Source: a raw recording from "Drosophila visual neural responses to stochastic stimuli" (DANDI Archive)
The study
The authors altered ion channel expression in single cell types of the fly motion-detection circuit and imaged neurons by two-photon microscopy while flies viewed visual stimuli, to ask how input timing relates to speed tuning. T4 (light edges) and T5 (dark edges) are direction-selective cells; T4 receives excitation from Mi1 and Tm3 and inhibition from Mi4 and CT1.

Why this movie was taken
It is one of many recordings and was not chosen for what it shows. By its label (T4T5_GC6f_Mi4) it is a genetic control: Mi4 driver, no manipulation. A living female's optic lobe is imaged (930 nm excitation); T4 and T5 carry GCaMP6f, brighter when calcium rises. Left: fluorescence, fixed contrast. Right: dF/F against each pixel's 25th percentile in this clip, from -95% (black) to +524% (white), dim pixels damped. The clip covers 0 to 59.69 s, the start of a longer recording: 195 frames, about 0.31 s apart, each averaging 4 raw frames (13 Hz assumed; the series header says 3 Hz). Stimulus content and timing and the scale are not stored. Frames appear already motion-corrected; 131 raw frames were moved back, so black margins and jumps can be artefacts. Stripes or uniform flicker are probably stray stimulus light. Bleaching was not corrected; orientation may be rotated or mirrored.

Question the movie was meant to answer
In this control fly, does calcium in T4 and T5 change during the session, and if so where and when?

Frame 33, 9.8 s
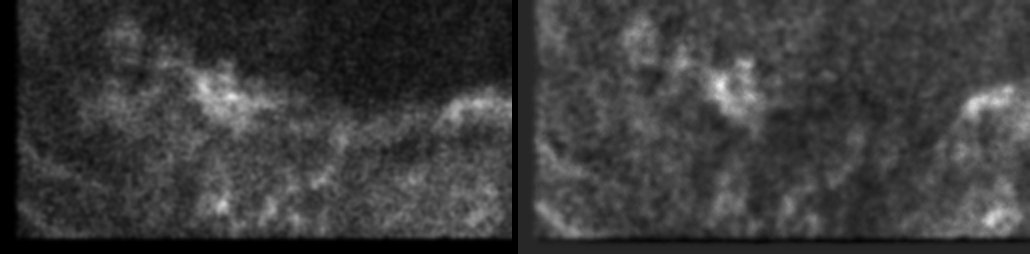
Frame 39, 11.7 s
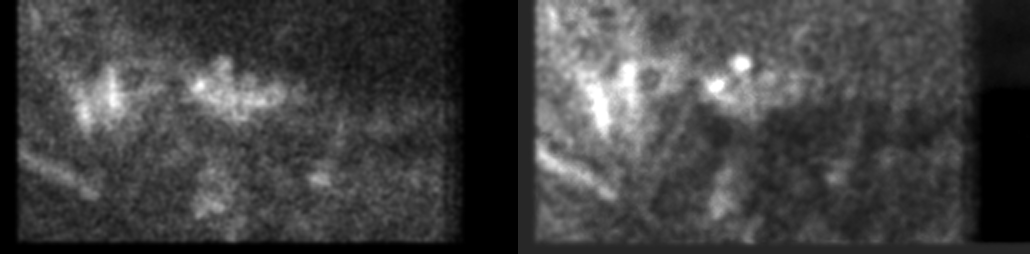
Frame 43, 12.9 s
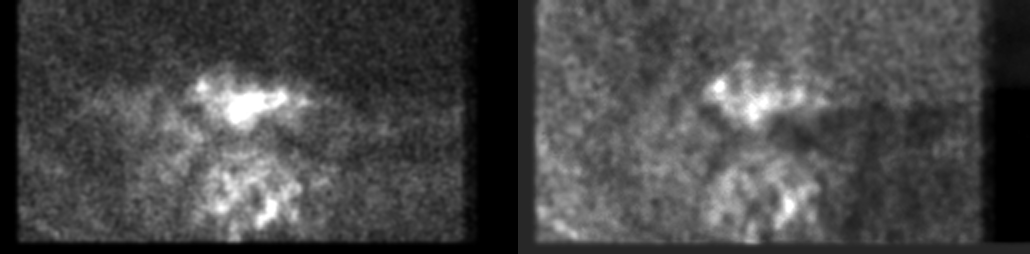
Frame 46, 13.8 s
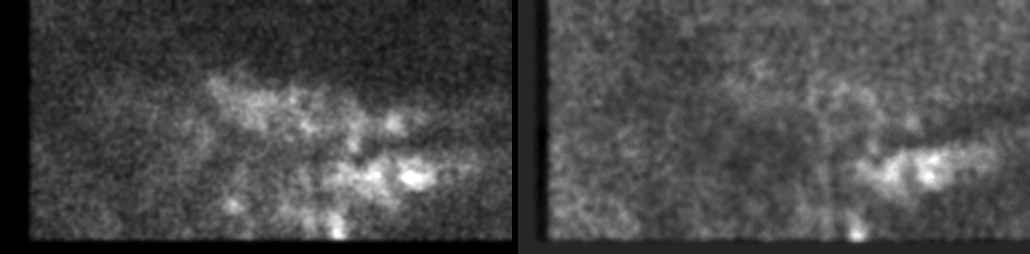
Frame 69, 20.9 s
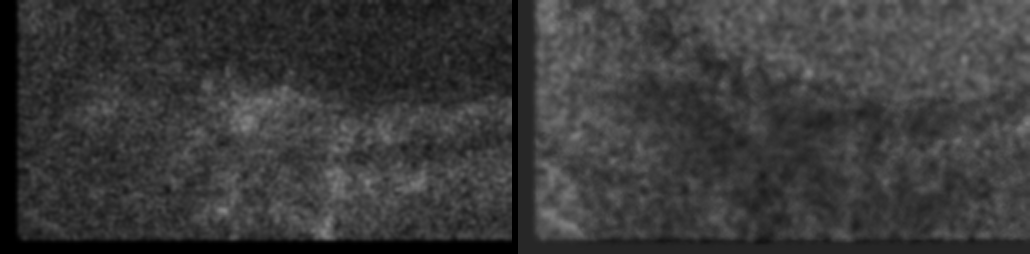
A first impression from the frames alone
Forward waves fall late and reverse waves early within each light change, as if the imaged columns view one side of the display. Seen: light rises at about 8.6-13 s and falls at 21.5-26 s, and the forward waves occupy the later part of each (from about 10.8 and 23.4 s). In the changes at 32.6-38 and 46-51 s, the reverse waves occupy only the first part or slightly precede it (32.6-35.4 and 45.2-47.4 s). Inference: an edge crossing the display reaches these columns late from one side and early from the other. This explains why the second dark wave seems to precede the fall in light, and it argues against uniform flicker or brain movement as the cause.

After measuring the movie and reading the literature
Leaked screen light shows edges sweeping both ways
In six of six flies, waves of calcium activity crossed the motion-detecting cells in opposite orders, and in four of six they came late in the first light changes and early in the later ones, as expected if an edge swept a screen one way and then back.

T4 and T5 cells form an ordered map of visual space, so an edge crossing a screen should light them up in sequence. The first reader noticed that two right-going waves fall late in a change of background light, and two left-going waves early. The decisive check, a stimulus log, does not exist here, so the stimulus itself remains inferred.

The pixels agree. In the main movie waves run from x=60 to about 380 at 11.7-14.2 s and 24.0-25.8 s, and back from the right at 32.9-35.7 s and 45.2-47.4 s. At the median wave time the light has completed 90% and 88% of its change in forward passes, but 34% and 19% in reverse passes.

If position sets timing, a patch reached late one way is reached early the other way, and its two times sum to a constant. This held better than the same-direction model in 20 of 21 comparisons over six movies. In main, passes 1 and 3 scatter by 0.17 s around the sum and 1.17 s around the difference. The one opposing case was rec_15982990, passes 2 and 4. Correlations weaken when blocks outside the main-wave windows are kept, and one of four main comparisons lost its correlation when shifted frames were dropped.

The background light gives separate evidence. Reversing its forward curve around the centre set by the waves predicts the reverse curve in four of six movies without a free shift. In two of six (rec_15982470 and rec_15982990) this fails at the 0.3 s latency found in main, and pass 3 is not early. All six flies nevertheless reverse wave order.

So reversing edges are well supported, and the dark wave that seems to precede the dimming needs no anticipation. That the columns view one side of the display is less secure. Over a range of assumed onsets they lie 67-76% along the forward sweep, but uneven light collection could contribute. Near-stationary activity at 9.5-10 and 49 s does not follow the map; a response to the light step or a focus shift is possible and untested.

The source paper could not be opened, and its record gives no stimulus details. Mapping T4/T5 receptive fields from moving edges with a delay correction is published (PMC8769539), and opening recordings with such edges is established practice (PMC13211874). The finding is real but ordinary: the expected signature of moving edges on a retinotopic map. What remains is practical: leaked light can partly replace a missing stimulus log.

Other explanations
1. Full-field ramps with internally generated waves. For: light raises the whole field, though not evenly (10th-90th percentile 72-192 units in main). Against: order reverses, and six of six flies share pass times, with medians spread over about 0.5, 1.3, 0.8 and 1.0 s in passes 1-4. About 3%.
2. Brain movement or registration. For: 28 of 195 averaged frames in main are flagged as shifted, many in pass 1. Against: the reversal survives in the remaining frames except 1 vs 4 by correlation, and it occurs in five other flies. Below 2% for the waves; it may explain part of the activity at 9.5-10 and 49 s.
3. Real neural anticipation or direction-dependent latency. For: pass-4 waves start before the visible fall. Against: one map plus one latency fits. About 3%; not separately testable without the log.
4. Edges reverse, but the offset comes only from uneven light collection, with columns near mid-display. For: two of six flies give weaker light timing. Against: the onset-based estimate. About 20%.
5. Scattered GCaMP light mimics the background. It adds bumps of up to 0.12-0.51 of the step and probably delays the apparent falls, but sustained bright-minus-dark offsets do not grow with cell brightness (slopes -0.04 to -0.35). Rejected as main source.

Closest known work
Nearest opened: PMC8769539 (by passages). Same: GCaMP6f in T4/T5 axons, moving ON and OFF edges, receptive-field centres from responses to several directions with a delay correction, retinotopic maps. Differs: known stimulus, eight directions, single-axon ROIs. Left as new: only the use of leaked light in place of a stimulus log.
PMC13211874 (by passages): T4/T5 recordings always began with ON and OFF edges in four directions for ROI selection; different question, no stray-light timing in passages read.
PMC5582866 (by passages): optic-lobe areas columnar and retinotopic; no travelling wave or stray light in passages read.
PMC5047565 (opened): gratings and lobula-plate topography; no edge timing.
PMC8371135 (by passages): projector set-up with stimulus timestamps; no such analysis in passages read.

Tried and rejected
Could processing produce it? Averaging four frames gives 0.31 s sampling, shorter than the leads and lags in main (1.3-2.1 s). Registration shifts were tested by exclusion. The excerpt covers only the first four passes, so later repeats, which the first reader named as a refuting test, were not examined.
Windows that select the main wave favour the map. Unwindowed, the sum stays tighter than the difference in all comparisons except rec_15982990 2 vs 4, but correlations weaken. Blocks are not independent; the fly is the replicate.
An agreement of 5.4 and 5.2 s between wave-based and light-based sweep durations, given in my first version, was withdrawn: it was hand arithmetic and is circular, because the latency came from the same data. The first version's claim that flies agree within 0.7 s was also wrong and is corrected to 0.5-1.3 s.
Hand-picked dark regions were contaminated in rec_15982470 and rec_15982990; darkest-pixel and quiet-pixel sets still left pass 3 non-early in both.

